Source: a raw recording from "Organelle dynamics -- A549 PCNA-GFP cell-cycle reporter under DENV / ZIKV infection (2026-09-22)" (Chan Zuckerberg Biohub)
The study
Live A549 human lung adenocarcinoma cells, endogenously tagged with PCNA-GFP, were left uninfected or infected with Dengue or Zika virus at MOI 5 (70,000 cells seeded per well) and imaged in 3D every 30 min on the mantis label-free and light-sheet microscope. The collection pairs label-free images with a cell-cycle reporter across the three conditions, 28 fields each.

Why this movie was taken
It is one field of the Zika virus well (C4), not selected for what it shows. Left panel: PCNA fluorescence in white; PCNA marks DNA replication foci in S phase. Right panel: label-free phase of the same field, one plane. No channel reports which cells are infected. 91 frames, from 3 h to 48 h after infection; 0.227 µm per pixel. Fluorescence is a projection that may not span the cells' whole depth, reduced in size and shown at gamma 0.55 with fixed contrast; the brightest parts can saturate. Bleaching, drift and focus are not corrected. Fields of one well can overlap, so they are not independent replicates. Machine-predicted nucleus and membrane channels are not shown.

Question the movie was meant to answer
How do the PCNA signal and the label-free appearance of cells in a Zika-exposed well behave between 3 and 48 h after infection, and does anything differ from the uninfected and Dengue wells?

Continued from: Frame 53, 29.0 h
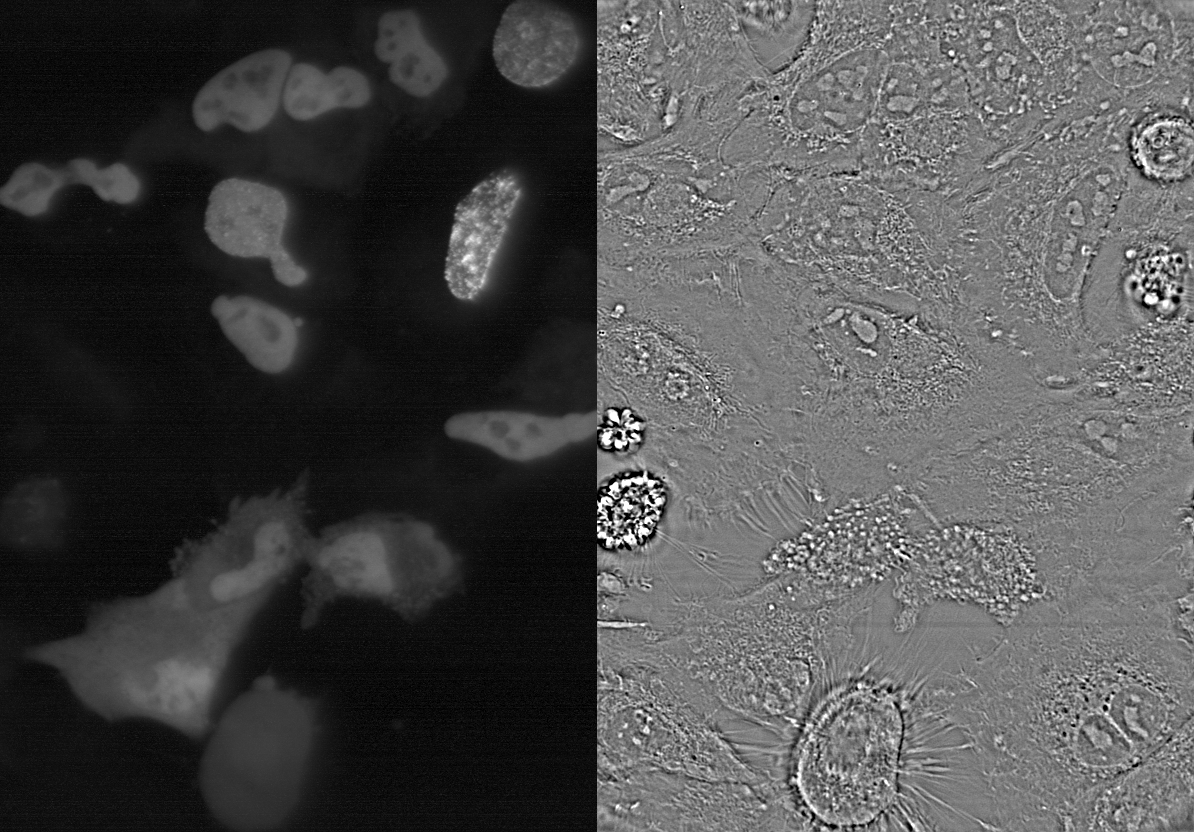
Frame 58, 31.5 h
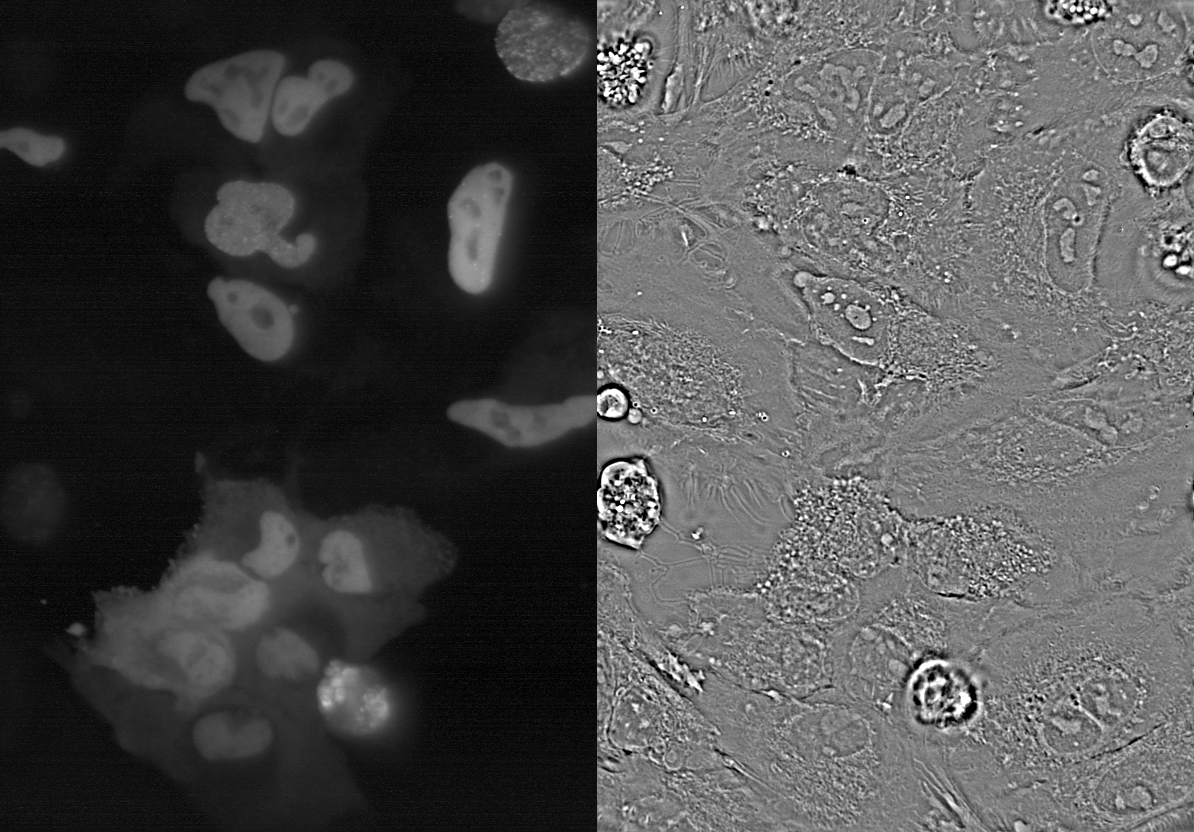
Two mitoses finish and another S phase ends. The lower pair's remaining member was in true envelope breakdown, not interphase rupture: by 29.5 h it is a sphere with a dark central band, probably the metaphase plate, and by 30 h it is two blebbed daughters that flatten while their nuclei re-form. The bottom-edge cell also appears to have divided, its PCNA spread through flat cytoplasm by 29.5 h and two faint nuclei re-forming between 30 and 31.5 h. Its division fell between frames, so the separation of daughters is inferred.

The elongated nucleus shows sparse, bright late foci at 31 h and smooth PCNA at 31.5 h, consistent with rapid clamp unloading about 13 h after S entry, as in uninfected cells. The nucleus with the extension grows more lobed. Its foci have faded to about half the contrast they had at 20 h but have not vanished, 15 h after entry, so its replication is winding down or stalling.

A refractile round body with clumped PCNA appears beside the new daughters. It may be the loosely attached dead cell returning; its clumps need not be replication foci. A rough body at the upper left adds probable death, with cause unknown.

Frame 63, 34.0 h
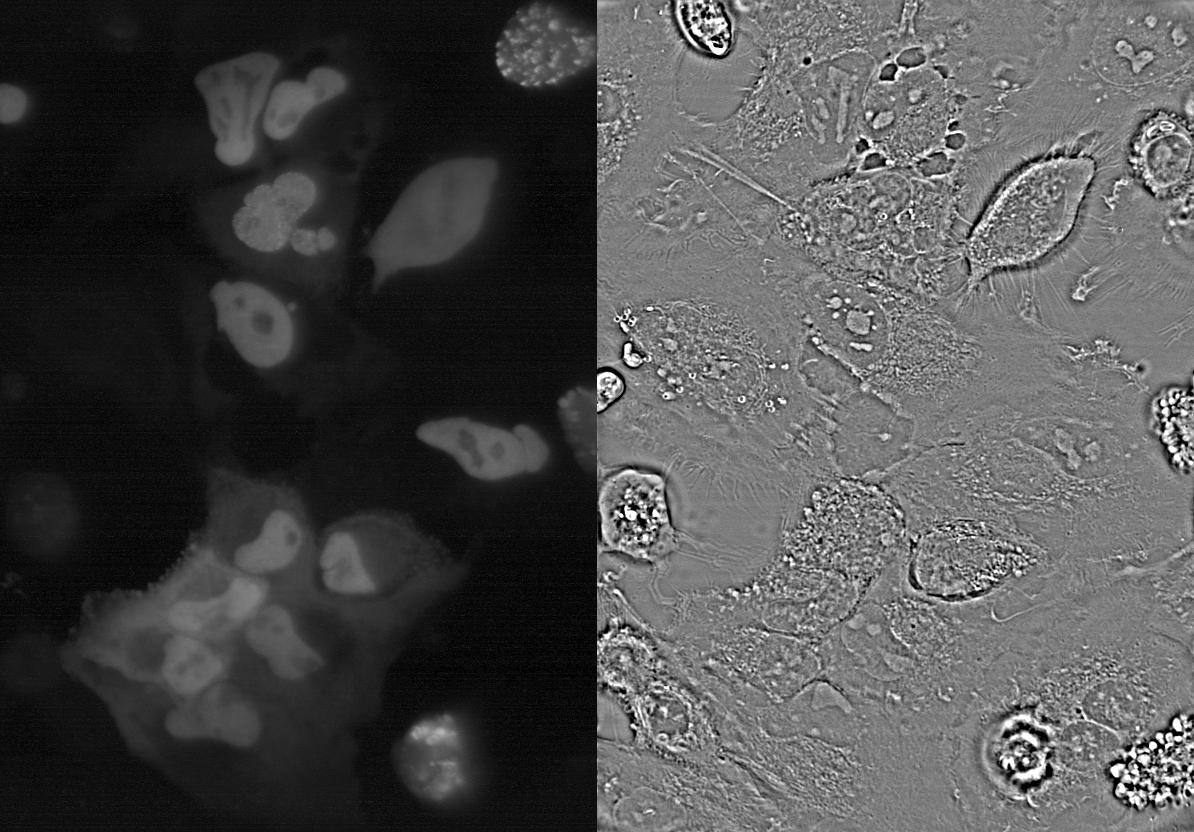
The cell with the elongated nucleus enters mitosis as deaths accumulate. Its PCNA stays smooth and nuclear from 31.5 to 33.5 h. By 34 h it fills a spindle-shaped cell pulling in on retraction fibres, so the envelope has opened after about 2 to 2.5 h of visible G2. The upper-right nucleus moves towards late S, its foci becoming brighter and more separate. The nucleus with the extension keeps weak foci 17.5 h after entry while its extension pinches into small round lobes.

A PCNA-poor cell at the lower right contracts by 32.5 h and becomes a cluster of blebs by 33.5 h, a speed that suggests apoptosis. A blebbed body containing PCNA, probably also dying, enters at the right edge. The clumped-PCNA body slides off the daughters, supporting a loosely attached dead cell.

Pale compartments lacking PCNA ring one upper cell from 33.5 h. In other work Zika causes ER-derived vacuolation, but their peripheral position also fits macropinosomes or gaps opening between cells.

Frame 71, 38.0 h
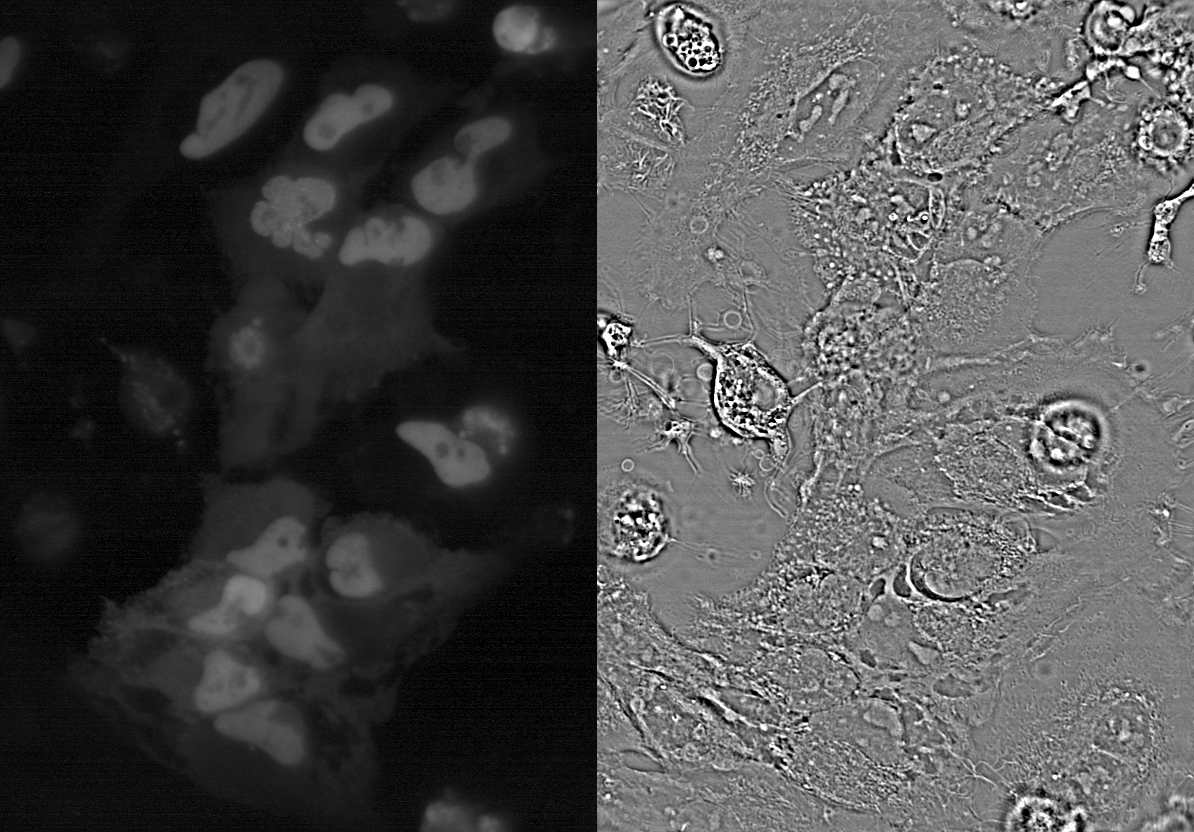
Death now reaches cells with clear PCNA-tagged nuclei, while division continues beside them. The budded nucleus is intact at 36 h. By 36.5 h it has compacted and brightened as its cell and a PCNA-poor neighbour retract into blebs, and by 38 h only a small, dim ring remains. This suggests apoptotic condensation followed by PCNA loss or leakage. The upper-right nucleus leaves S phase by 35.5 h, about 16.5 h after entry, its foci replaced by smooth PCNA. By 38 h it is shrunken amid blebs with PCNA still concentrated, favouring death over mitotic entry. Zika could drive this clustering, but infection is unmarked.

The spindle-shaped mitotic cell splits by 34.5 h. Its daughters re-import PCNA by 35.5 h, but their nuclei become lobed, one stretching into a dumbbell. The nucleus that had the extension folds into a rosette and keeps only faint specks 21.5 h after S entry, its texture now close to that of smooth nuclei. Its replication has therefore stalled or petered out without a normal late-S stage.

The pale compartments disappear by 38 h, favouring transient gaps or macropinosomes over lasting ER vacuolation.

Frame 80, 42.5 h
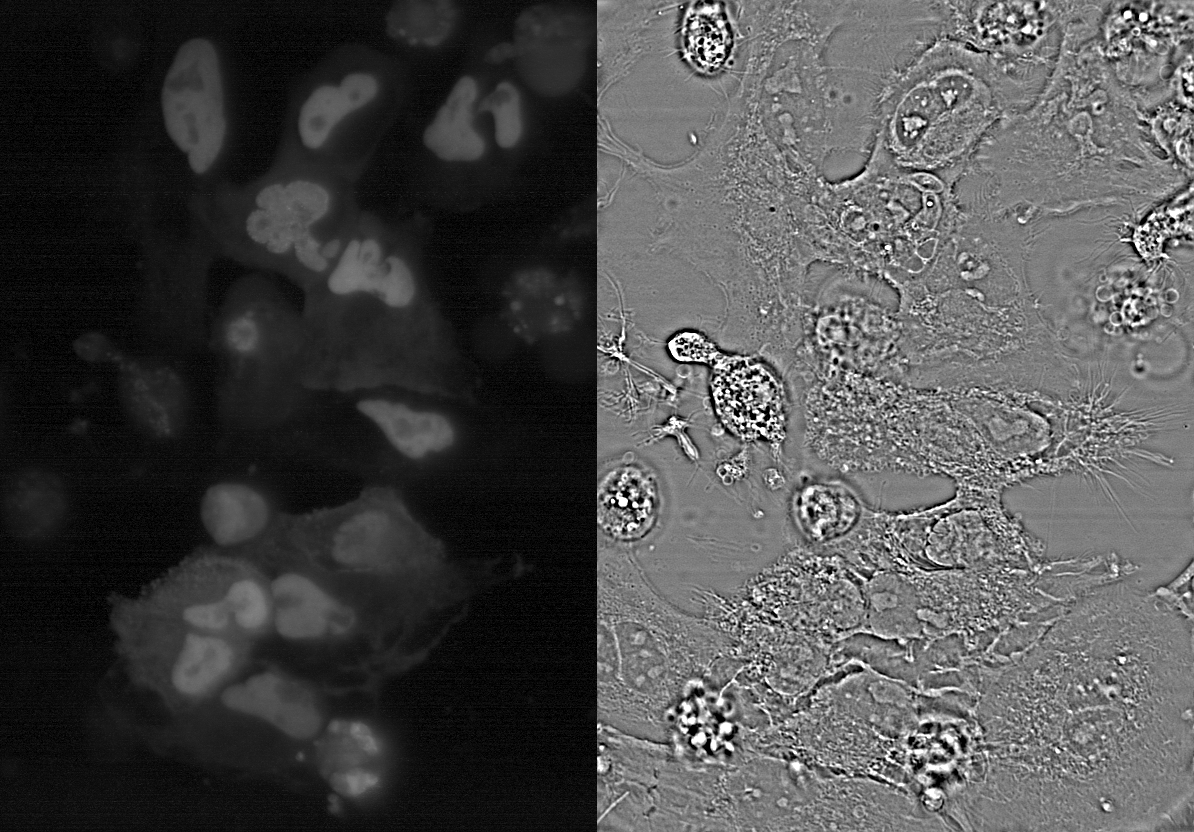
Death now outpaces visible cycling: no tracked PCNA-tagged nucleus clearly enters S phase or mitosis. In the lower cluster, the uppermost cell, probably a daughter of the earlier upper pair member, retracts into PCNA-containing blebs by 39 h, rounds by 40 h and leaves a rounded body with diffuse PCNA. That speed fits apoptosis, though secondary lysis is not evident. Its neighbour, probably its sister, fails another way: its nucleus loses about half its PCNA between 38.5 and 40.5 h as PCNA spreads through a cell that stays attached, consistent with a leaking nuclear envelope. A PCNA-poor neighbour also rounds and blebs from 40 h. The shrunken upper-right cell no longer concentrates PCNA in its nucleus, which supports death through loss of nuclear containment. Its cause, like the others', could be Zika or general stress.

The surviving nuclei keep deforming. The dumbbell bends until its lobes lie almost apart, and the nucleus below the rosette develops deep clefts, without foci in either. Cytoskeletal forces or a weakened lamina could do this. The rosette shows only faint specks, so whether it is still replicating cannot be told. The dying budded cell's PCNA ring persists, so complete clearance is slow.

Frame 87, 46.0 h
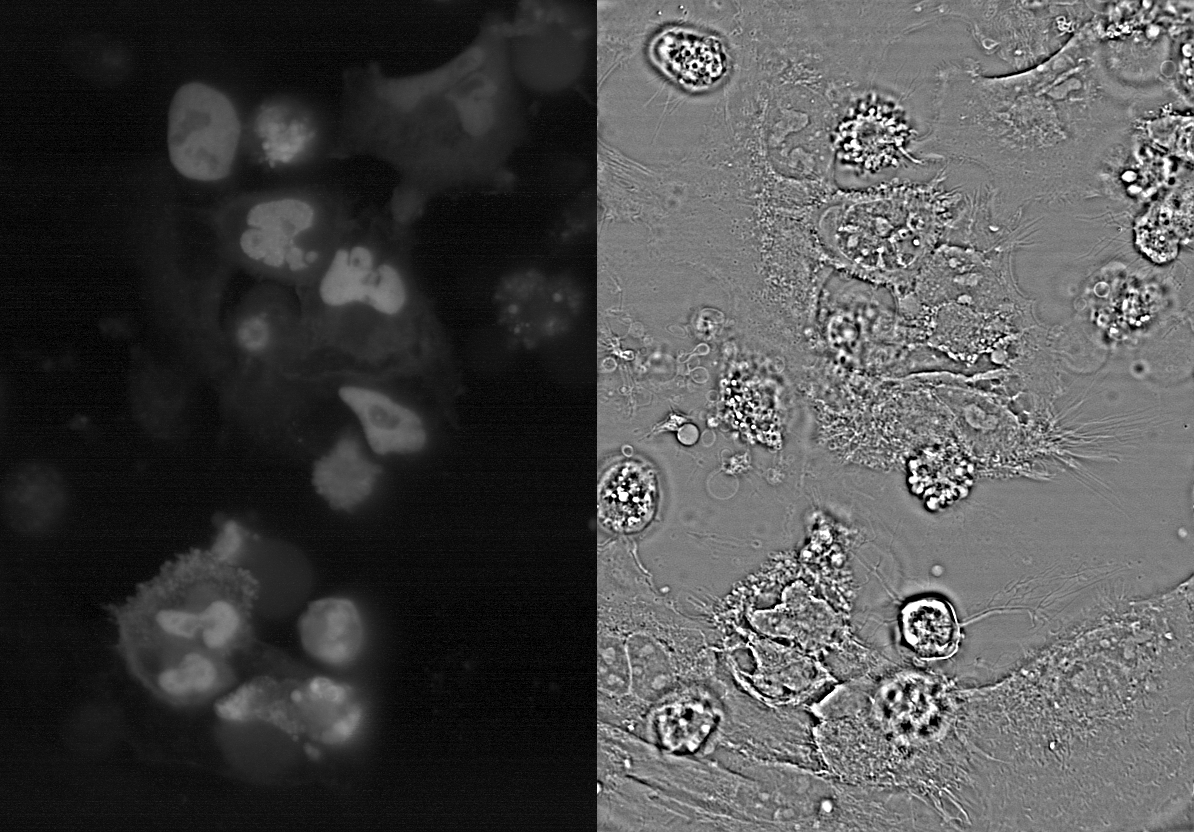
Death now sweeps through the PCNA-tagged cells, with no visible S entry or mitosis. In the lower cluster, one nucleus shrinks by 43.5 h as its cell rounds into a refractile ball. Its upper neighbour, whose nuclear PCNA had already dispersed, pulls away from the cluster at the same time and becomes blebs by 45.5 h; the bottom nucleus breaks up into patchy PCNA by 46 h. The cell above the rosette condenses its nucleus by 43.5 h and then blebs. These sequences suggest apoptosis. Zika is the likeliest driver, since uninfected fields show no such wave at this age, but no signal marks infection.

The bent dumbbell fails differently. By 44 h its PCNA floods a still-flat cell, which never rounds over the next 2 h, favouring nuclear-envelope rupture over mitosis.

Secondary lysis, not evident earlier, now probably occurs: the rounded lower body abruptly shrivels by 43 h and a dim balloon swells beside it, while a PCNA-poor blebbed body loses its refractile edge by 43.5 h. The rosette, its cleft neighbour and two lower nuclei still retain PCNA, so their envelopes remain largely sealed.

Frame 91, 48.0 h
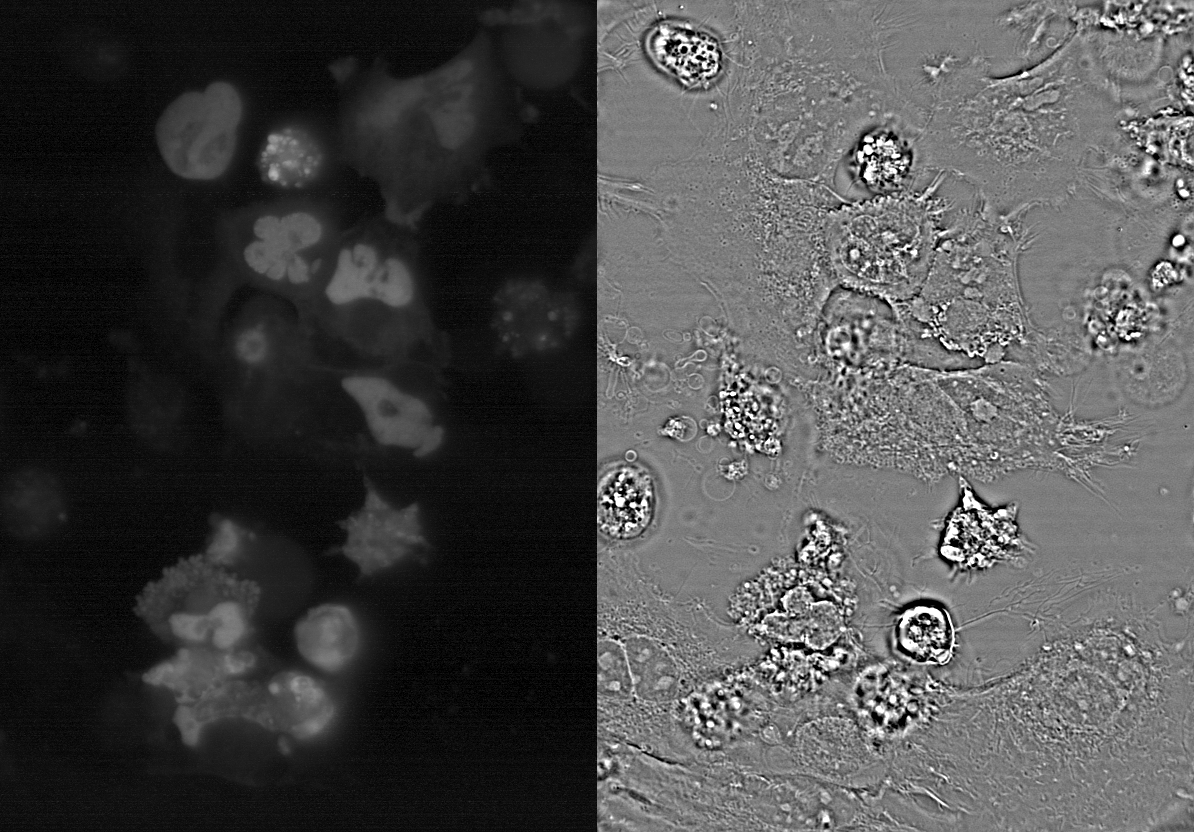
Death spreads further through the lower cluster, and the surviving nuclei keep deforming. The lower of its two remaining nuclei holds PCNA until 47.5 h, while its cell pulls inward and pushes out a dim PCNA-containing bleb. By 48 h the nucleus is gone and PCNA fills a ragged remnant, so cell contraction preceded loss of nuclear containment, consistent with apoptosis. Its upper neighbour still retains nuclear PCNA despite a retracting, blebbed margin. A blebbed cell nearby shrivels into a spiky, tethered body by 47 h, and the dying cell above the rosette compacts around bright PCNA clumps, probably condensed debris rather than replication foci.

The cell with the former dumbbell stays flat, further supporting envelope rupture. The upper smooth nucleus folds, and the angular one grows a polar bud from 47 h, suggesting envelope or lamina strain.

Flat PCNA-poor cells survive. Three uninfected fields are still confluent and dividing at this age, while a Dengue field and a second Zika field also hold many rounded, blebbed bodies. Infection therefore probably drives the death here, though attributing it cell by cell needs infection markers.

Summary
PCNA-GFP follows replication: clamps gather into foci in S phase, disperse at S exit, and spill through the cell when the nuclear envelope opens at mitosis. From 3 to 14 h these unsynchronised A549 cells cycled normally by eye: nuclei entered S, late foci dissolved, smooth PCNA lasted about 1–1.5 h before mitosis, and daughters rebuilt nuclei. Two sisters born at 12.5 h entered S at 18.5 and 19 h, after a G1 of about 6–6.5 h. That was the last S entry in view, although seven or so other nuclei with smooth PCNA were present then. Five followed S phases lasted 11.5–17 h, and four of those cells divided between 26 and 34.5 h; the fifth died soon after S exit. One more nucleus, replicating from 16.5 h, lost its foci gradually without a coarse late stage and folded into a rosette. Nuclei became lobed, dumbbell-shaped or folded. A PCNA-poor cell collapsed at 23.5 h, deaths accumulated from about 31.5 h, and PCNA-tagged cells died from 36.5 h. By 48 h rounded, blebbed remnants lay among a few deformed PCNA-bearing nuclei and flat PCNA-poor survivors.

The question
The Zika-exposed field and the uninfected fields look alike early and part late. S phase is not slower here: S phases traced in three uninfected fields lasted 13–16.5 h, against 11.5–17 h in this one. S entry does differ. In those fields at least eight nuclei entered S between 20 and 27 h, with further entries by eye at 32 and 38 h; here none did after about 19.5 h, while cells already in S finished and divided. That fits a late block before S phase, or death before entry, rather than a block within S, but cell numbers are small. The uninfected fields filled their gaps, with bare substrate near zero by 48 h, and kept dividing without a wave of rounded, blebbed cells. This field was closed at 21 h but about 8% bare at 48 h. A Dengue field had blebbing PCNA cells from about 24 h and many rounded bodies by 33 h, yet stayed covered; one nucleus there entered S at 28 h. A second field of the Zika well also accumulated dead cells, but it is not an independent replicate. Late death therefore goes with both viruses. Crowding, imaging light or the tag alone are unlikely causes, since uninfected cells shared them, but each condition is one well and no channel marks infection. Wild-type A549 cells survived six days after Zika at MOI 0.1 in other work [PMC7349056], so dose or strain may matter. Dimming of smooth PCNA cannot be read as lower expression, because bleaching and focus are uncorrected.

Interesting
1. S entry stops while S phase and mitosis run on. This could be a G1 block from infection or interferon, or chance among few cells. Confidence is moderate for the absence of entries, low for cause. Count S entries per G1 cell in all 28 fields of each well, with p21, p53 and viral antigen staining.

2. Nuclei lose shape, and one dumbbell nucleus released its PCNA at 44 h into a cell that stayed flat for 4 h; another lost nuclear PCNA near 40 h while still attached. This suggests a weakened lamina or cytoskeletal force rupturing the envelope. Confidence is moderate for rupture, low for a viral cause, because a simple outline measure did not separate infected from uninfected fields. Test with lamin staining, an NLS reporter, a rupture marker such as BAF, and viral NS3 or envelope staining.

3. PCNA-poor cells divide, yet some remain flat at 48 h while most PCNA-bright cells in view have died or deformed. PCNA-bright cells survive and divide in the uninfected wells, so the tag or light alone does not kill them; they may be more heavily infected or more sensitive once infected. Confidence is low, as PCNA-poor cells die too. Score survival against GFP level and viral antigen.

